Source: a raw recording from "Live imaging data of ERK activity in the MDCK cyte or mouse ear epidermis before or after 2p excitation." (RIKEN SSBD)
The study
The deposit holds live FRET recordings of ERK activity in MDCK cells and in the ear epidermis of living mice, before or after two-photon excitation of 2paRAF, a light-activated RAF1 construct. Expression of 2paRAF and of a nuclear ERK FRET sensor in this mouse is inferred from the rest of the deposit.

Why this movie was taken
It is the baseline made before photoactivation, in skin not treated with the phorbol ester TPA; no stimulus is given in it. It shows the basal layer in one two-photon plane (880 nm): 20 frames, 2 min apart, 0 to 38 min, 0.662 µm/pixel, each panel 339 µm wide. Left: sensor brightness (CFP + FRET, grey, gamma 0.7). Right: same field, hue is the FRET/CFP ratio, higher meaning more ERK activity: blue 0.80 or less, cyan, green 1.04, yellow, red 1.28 or more; brightness follows intensity, and saturated pixels are grey. Hue outside nuclei is unreliable. CFP and FRET channel identity is inferred. Images are offset-subtracted and spatially smoothed, with fixed contrast and no registration, so tissue drift may remain.

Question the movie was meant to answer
What is ERK activity in basal-layer nuclei before photoactivation, and does it vary across the field or over time?

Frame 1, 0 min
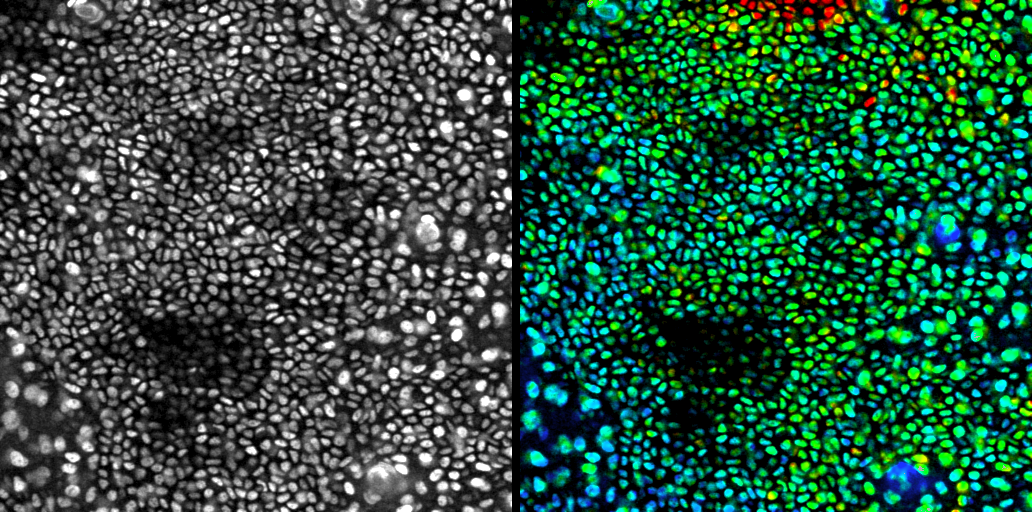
The basal keratinocytes form the proliferative sheet at the base of the epidermis, and at baseline most hold ERK at a low-to-intermediate level. Their small nuclei are tightly packed, and most have FRET/CFP ratios around or somewhat below 1.04, with neighbours often differing.

In these cells, growth factor receptors normally act through RAS to recruit RAF, which activates MEK and then ERK; ERK entering the nucleus promotes proliferation and shapes differentiation. The nuclear sensor reports the balance between ERK and opposing phosphatases. 2paRAF, presumably present, would let light enter this cascade at RAF, bypassing the receptor, but no stimulus is given here.

Activity is not uniform. A cluster of nuclei at the field border, between two rounded structures that are probably hair follicles, reaches ratios of 1.28 or more, with intermediate values around it. In mouse skin, ERK activity is known to spread from cell to cell in bursts through EGFR ligands, so this could be one, but a single frame cannot show spreading. Larger, sparser nuclei in one corner are probably suprabasal, caught because the sheet undulates; their lower ratios may partly reflect cell layer. In the dim patch, nuclei are too faint for reliable ratios.

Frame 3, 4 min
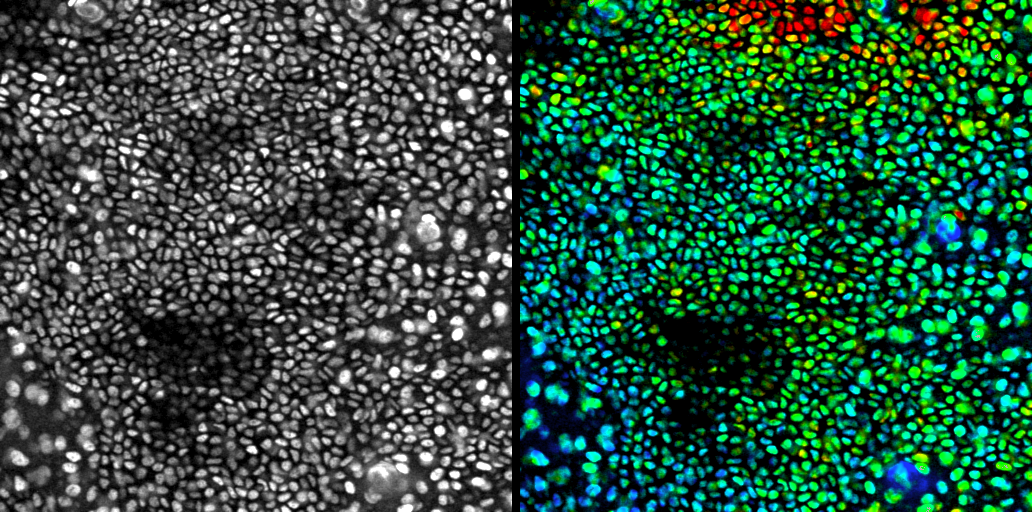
ERK activation is spreading through the basal sheet from the field border. Over 4 min, the high-ratio cluster between the two probable follicles extends inward by roughly two or three rows of cells. Nuclei that were intermediate reach about 1.28 or more, and intermediate values appear ahead of them. A second group switches on beyond one of these follicles, clearly by 2 min; it could belong to the same wave or have its own source outside the field. Nuclear positions and sensor brightness barely change, so cells are turning ERK on in place rather than drifting into view.

This strengthens the burst interpretation. Probably, active cells shed EGFR ligands that engage receptors on their neighbours and restart RAS–RAF–MEK–ERK signalling there, though the frames do not show the ligand.

One nucleus beside another probable follicle also rises, without its neighbours, so not every activation recruits a group. Most of the remaining sheet stays near its starting level.

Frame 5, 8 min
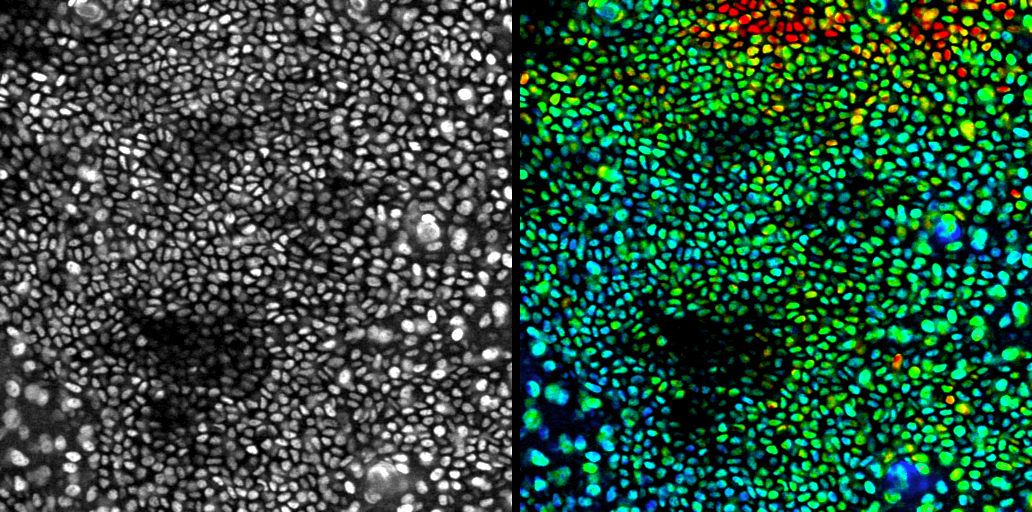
The ERK wave keeps moving through the basal sheet, now mostly sideways along the field border and away from the follicle that separates the two groups. Between the two follicles, activity reaches about 30 µm inward, hardly farther than at 4 min, while nuclei on the far flank climb to about 1.28 or more. On the other side of the shared follicle, the second group gains high-ratio nuclei and a wider intermediate fringe by 6-8 min, again farther from that follicle. Both groups therefore probably belong to one wave spreading from near it, perhaps from just beyond the field.

The rear of the wave is already switching off. Of 21 border nuclei that were high at 0 min, 12 are still raised at 8 min, but six have fallen below 1.10, and the cells nearest the shared follicle decline first. Each activation thus outlasts several minutes before phosphatases and feedback probably overtake RAF-MEK input. The slower inward advance could mean that ligand is thinning out with distance or that cells ahead are less responsive.

The lone nucleus beside another follicle is back at baseline at 6 min. Its position and brightness did not change, so a brief ERK pulse is likelier than a passing cell. Two new isolated nuclei rise at 8 min, and the rest of the sheet holds its baseline.

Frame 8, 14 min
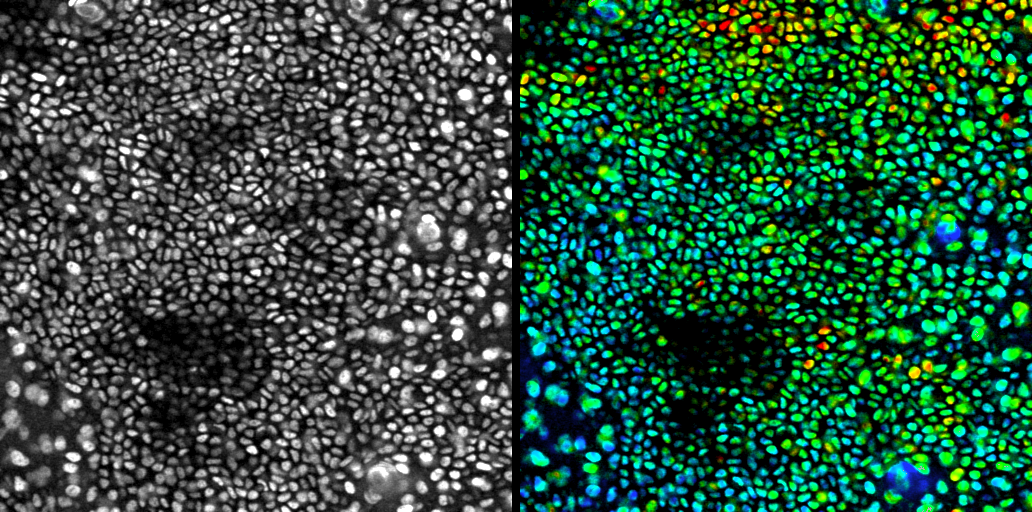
The ERK wave is now switching off from its rear. Between the two follicles, most nuclei that were at 1.28 or more at 8 min have fallen to intermediate values by 14 min. Cells next to the follicle shared by the two groups are lowest, at about 1.06, while those on the far flank, which switched on later, still average about 1.15. The second group has dimmed in the same order, its part nearest that follicle first. Nuclear positions hold, so this is deactivation rather than cells leaving the plane. The wave has therefore moved sideways as a band of activation followed by shut-off, but inward it adds only scattered intermediate-to-high nuclei and is dying out. Phosphatases probably now outweigh MEK input, as ERK feedback on SOS and RAF sets in, receptors are internalized or ligand runs low.

Away from the wave, a few nuclei among the larger cells on one side stay raised for 4-6 min, and a neighbour joins them. Three nuclei beside the dim patch rise by 12-14 min. Their brightness and position hold, so these are probably local ERK activations, though other spots fade within one frame.

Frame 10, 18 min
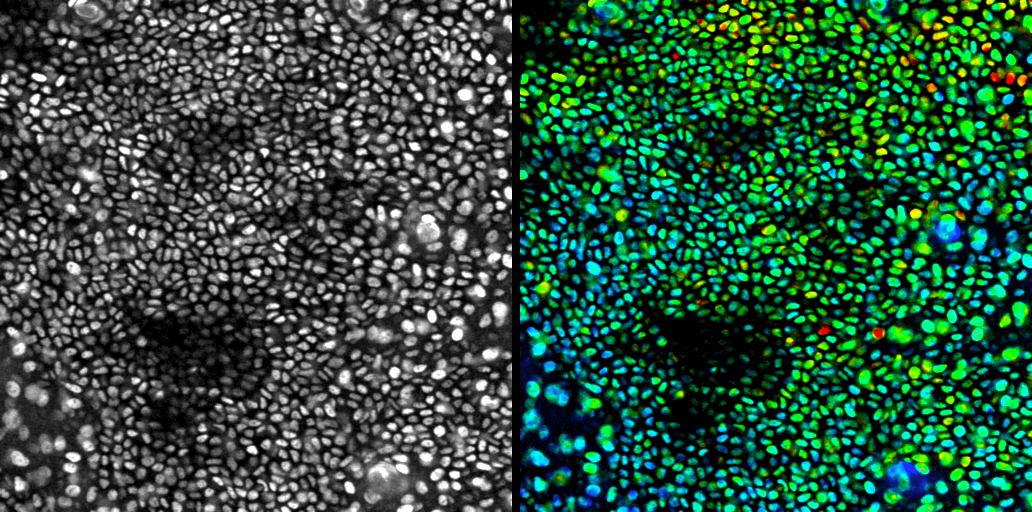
The sheet is returning toward baseline as ERK switches off through the rest of the wave. Between the two follicles only a few nuclei remain well above intermediate at 18 min, and the second group has mostly fallen too. The zone stays slightly above the cells farther inward, so shut-off is not complete. About half of the border cells already active at 0 min were still active at 10 min, whereas others had switched off within 4-8 min, so pulse length varies between neighbours.

Small local activations continue. A short row of three or four adjacent nuclei at the flank of the second group rises to about 1.2-1.28 by 18 min. Cells closer to the shared follicle peaked earlier, so this is perhaps a late relay of the wave. Of the trio beside the dim patch, one stays high while its neighbours drop. The high pair among the larger cells has fallen, while a nearby nucleus climbs over 4 min. Neighbours therefore run different ERK time courses, probably reflecting differences in ligand exposure, receptor state or feedback. Several dim, isolated spots last only one frame and are not convincing activations.

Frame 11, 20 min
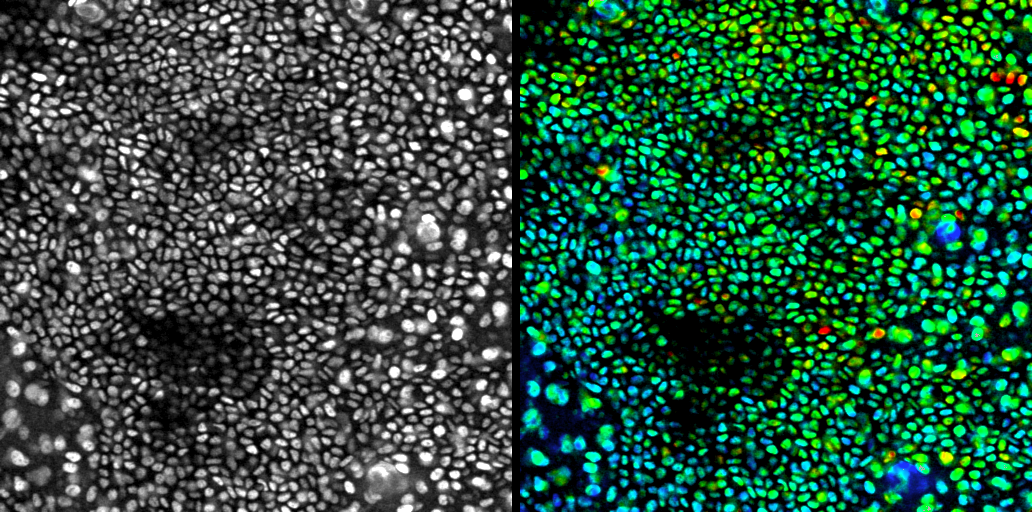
ERK signalling keeps falling back to baseline where the wave passed, while small local activations persist. Between the two follicles, most nuclei that were still above intermediate at 18 min are now near 1.04, so shut-off there is nearly complete. No new front appears farther inward.

The short row of adjacent nuclei at the flank of the second group remains at about 1.28 or more, and one or two nuclei a few cells further along the same border rise. That fits a late, short-range relay, though a separate source outside the field is possible. The persistent nucleus beside the dim patch stays high, whereas one among the larger cells starts to decline. Beside a follicle, a round nucleus and a dimmer neighbour are raised. Across the same follicle, the nucleus that pulsed at 2-4 min fires again, rising at 18 min and reaching about 1.2 at 20 min, so a cell can switch ERK off and become responsive again within about 15 min.

On the opposite side, a bright, hazy nucleus rises from about 1.06 to 1.20. It has been in the plane since the start and does not brighten, so ERK activation explains the change better than a cell moving in, although its blurred outline makes the ratio less certain.

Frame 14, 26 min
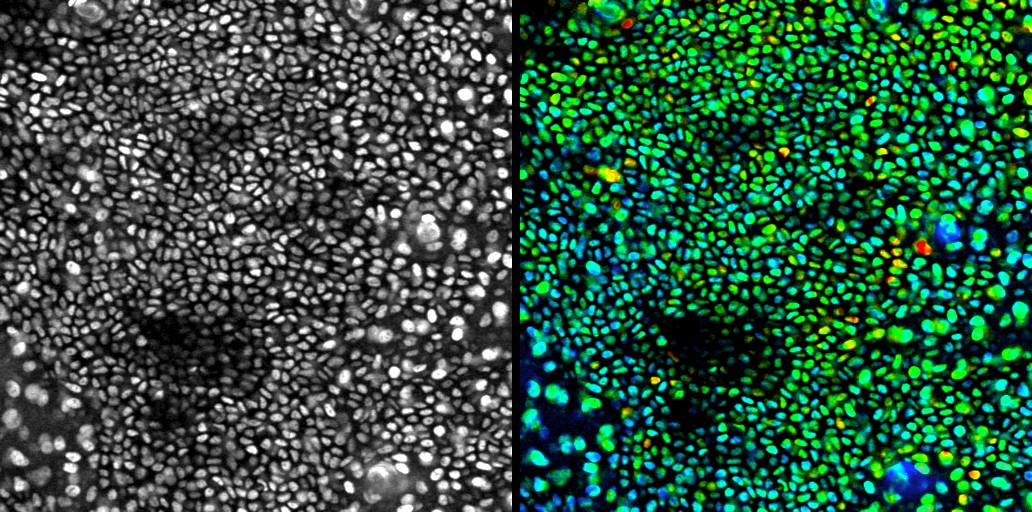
ERK signalling has settled into a low baseline with small, local activations in place of a travelling wave. Between the two follicles most nuclei stay near 1.04, and no new front appears. The short row at the flank of the second group has now switched off too, falling steadily from about 1.28 or more at 20 min to intermediate by 24-26 min. The persistent nucleus beside the dim patch and the one among the larger cells also decline. Even isolated activations are therefore transient, probably because feedback and phosphatases end each pulse.

A new activation builds beside the follicle on the larger-celled side: one nucleus climbs over 22-26 min to about 1.28 or more, and a few cells nearby reach intermediate-to-high values. At least one of those cells was raised as early as the nucleus at the follicle, so it need not be the source. Short-range ligand release or a shared cue could explain the group, which remains small.

On the opposite side, the activity of the hazy cells shifts: the first spot declines, while the adjoining nucleus and a few close neighbours rise by 24-26 min. Their brightness and positions stay steady, so staggered activation of neighbouring cells, perhaps by local relay, is likelier than one bright cell moving.

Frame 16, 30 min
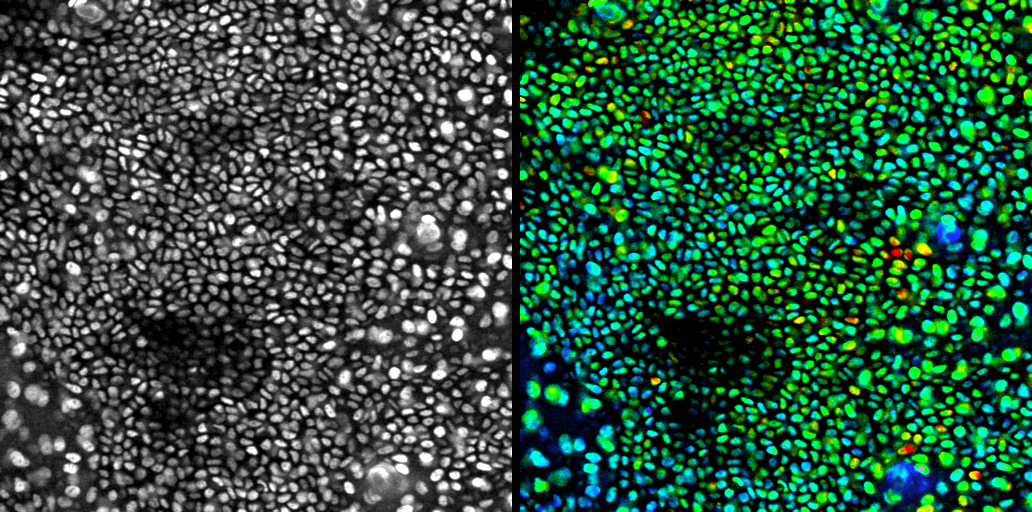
ERK activation shifts among neighbours beside the follicle on the larger-celled side. The nucleus next to the follicle, at about 1.28 or more at 26 min, falls steadily to intermediate-to-high by 30 min. Meanwhile two nuclei farther from the follicle, about 10 and 18 µm away from it, climb to about 1.28 or more, and another rises a few cells away. Nuclear positions and brightness hold, so this is staggered switching in place. It could be a short-range relay, probably by EGFR ligand, with the first cell already being shut off by feedback and phosphatases. The order is not a simple outward one, however: the more distant of the two was already raised at 26 min, whereas the nearer one jumped from baseline only at 28 min. A shared cue with different delays is therefore equally possible. The surrounding sheet does not follow, so the group remains a few cells wide.

A second small focus starts near another follicle, where one nucleus rises by 28 min and stays high, with two neighbours reaching intermediate-to-high by 30 min. Beside the dim patch, a single nucleus stays near 1.2 from 26 to 30 min without its neighbours. The activity among the hazy cells on the opposite side is fading, as in other brief local pulses. The earlier wave zone stays near baseline.

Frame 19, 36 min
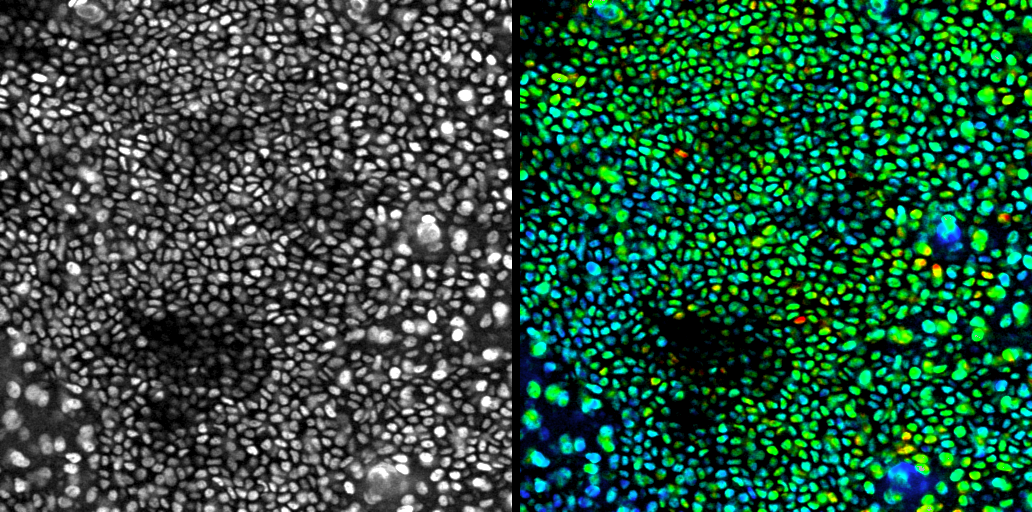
ERK activity beside the follicle on the larger-celled side moves to other cells without spreading outward. The two nuclei that peaked at 30 min fall within 2 min. At least two others alongside the follicle, no farther from it, jump from near baseline to a high ratio at 32 min; one has fallen to intermediate-to-high by 36 min, while the other is still high. Their brightness and positions are unchanged during the jump, so these are real, fast activations in place. On the follicle's far side, one nucleus is high by 36 min and another climbs more slowly over 32-36 min. EGFR ligand released around the follicle could trigger cells in staggered order, but a 2 min interval cannot resolve who signals to whom.

Near the other follicle, the focus peaks until 32 min and then subsides to intermediate-to-high, with no wider recruitment. Beside the dim patch, one nucleus stays at about 1.28 or more from 32 min; a nucleus some 20 µm away is raised at 34 min but dips by 36 min. The pulses thus vary in length, probably through different feedback strength, while most of the sheet remains at baseline.

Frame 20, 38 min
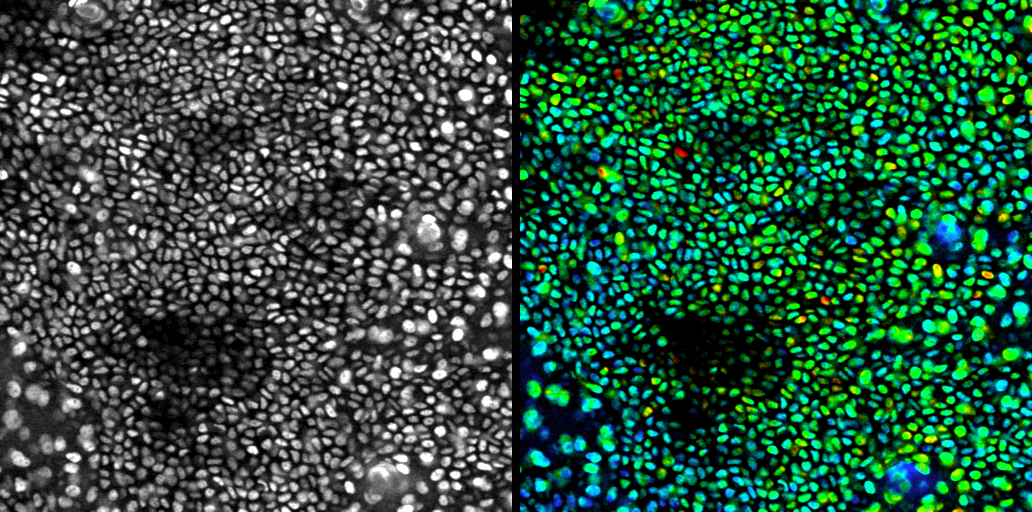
The skin ends its baseline with ERK still turning on and off in individual basal cells, while most of the sheet stays low to intermediate. Beside the follicle on the larger-celled side, two neighbours of the active nucleus drop to near 1.04 and that nucleus eases only slightly. A far-side nucleus that was high at 36 min also falls, while two others a few cells away, climbing slowly since 32-34 min, reach about 1.2. Beside the dim patch, the long-active nucleus declines as one about 20 µm away, which was raised at 34 min and dipped at 36 min, reaches about 1.2 or more. Relay is possible, but so are independent pulses, each probably ended by feedback and phosphatases. The focus at the other follicle keeps subsiding.

Elsewhere, an isolated nucleus already high at 36 min stays high or rises slightly; other new spots have no later frame to confirm them.

Baseline ERK therefore varies without deliberate stimulation: one local wave faded, then small asynchronous activations continued. A response to 2paRAF photoactivation would have to exceed both.

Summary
Basal keratinocytes normally turn receptor signals into ERK activity through RAS, RAF and MEK, while phosphatases and feedback turn it off. Here most nuclei kept low-to-intermediate ERK activity throughout, but one burst was already under way at 0 min between two probable follicles at the field border. By 4-8 min it had recruited cells inward and sideways, and a second group beyond one follicle had joined. On both sides of that shared follicle, cells farther away peaked later, so the two groups probably belong to one wave from near it, perhaps from beyond the field. Nuclei stayed in place, so cells were switching ERK on rather than moving into view. Shut-off began by 8 min in the cells nearest that follicle and was nearly complete by 20-26 min; single pulses in the zone usually lasted about 6-10 min. EGFR ligand passing between neighbours probably drove the spread: in mouse skin treated with TPA, blocking EGFR or metalloproteases makes such bursts rarer (PMC4337632). The ligand was not imaged here.

Small activations then continued in single cells or groups of a few, notably beside a follicle at 26-36 min. They rose and fell at different times, and none became a second wave. At 38 min most cells remained at baseline, with scattered active nuclei.

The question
The movie answers the question clearly for this field, though only by ratio. The median basal nucleus has a FRET/CFP ratio of about 0.97-0.98 in every frame, and about 80-87% of nuclei are below 1.04. Activity varies across the field: at 0 and 8 min the border groups reach about 1.28 or more while most of the sheet stays low, and a lasting regional difference runs from about 0.92 where nuclei are large and sparse to about 1.0 along the border that the wave crossed, which may partly reflect cell layer. It also varies over time: nuclei above 1.16 rise from about 2% at 0 min to nearly 5% at 8-10 min and stay at 1% or less from 20 min, as different small foci appear. It is only a partial answer for skin in general, because this is one plane, one field and 38 min. Another baseline recording in the deposit shows a slow, field-wide rise in ratio instead, although tissue drift could contribute to it. Dim nuclei and depth changes limit the ratios, and the movie cannot exclude weak 2paRAF activation by imaging light.

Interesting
1. The burst reached only about 30 µm inward but far along the border, where peak times shifted by only about 4 min over some 70 µm. Known bursts in mouse ear travel at about 1.5 µm/min to a radius near 48 µm and weaken with distance (PMC4337632). A front arriving obliquely from beyond the field would look fast along the border; a shared cue or several sources could too. The limited inward reach is fairly certain; the cause is not. Imaging a wider field while blocking EGFR or ADAM proteases would test ligand relay, and giving EGF ahead of a front would test responsiveness.

2. The wave spread away from a probable follicle, and several late activations lay beside follicles in staggered order. In mouse ear, about half of such bursts start within 50 µm of a follicle, in about a quarter of the skin area, and often repeat from one spot (PMC4337632). Here about a quarter of late-active nuclei lay that close, against 17% of all nuclei, so confidence from this movie alone is low. Follicles may supply ligand or house more responsive cells. Tracking nuclei in many fields and comparing event positions with randomized ones would test it.

3. Some nuclei stayed active for several minutes without recruiting neighbours, as beside the dim patch, and one beside a follicle pulsed twice, at 2-4 and 18-20 min. ERK activation alone may not be enough to start relay, perhaps because ligand release needs a stronger or longer pulse. Confidence is moderate for the isolated pulses and low for the explanation. Photoactivating 2paRAF in single cells and in groups at graded doses, with z-stacks to exclude focus shifts, would test it.

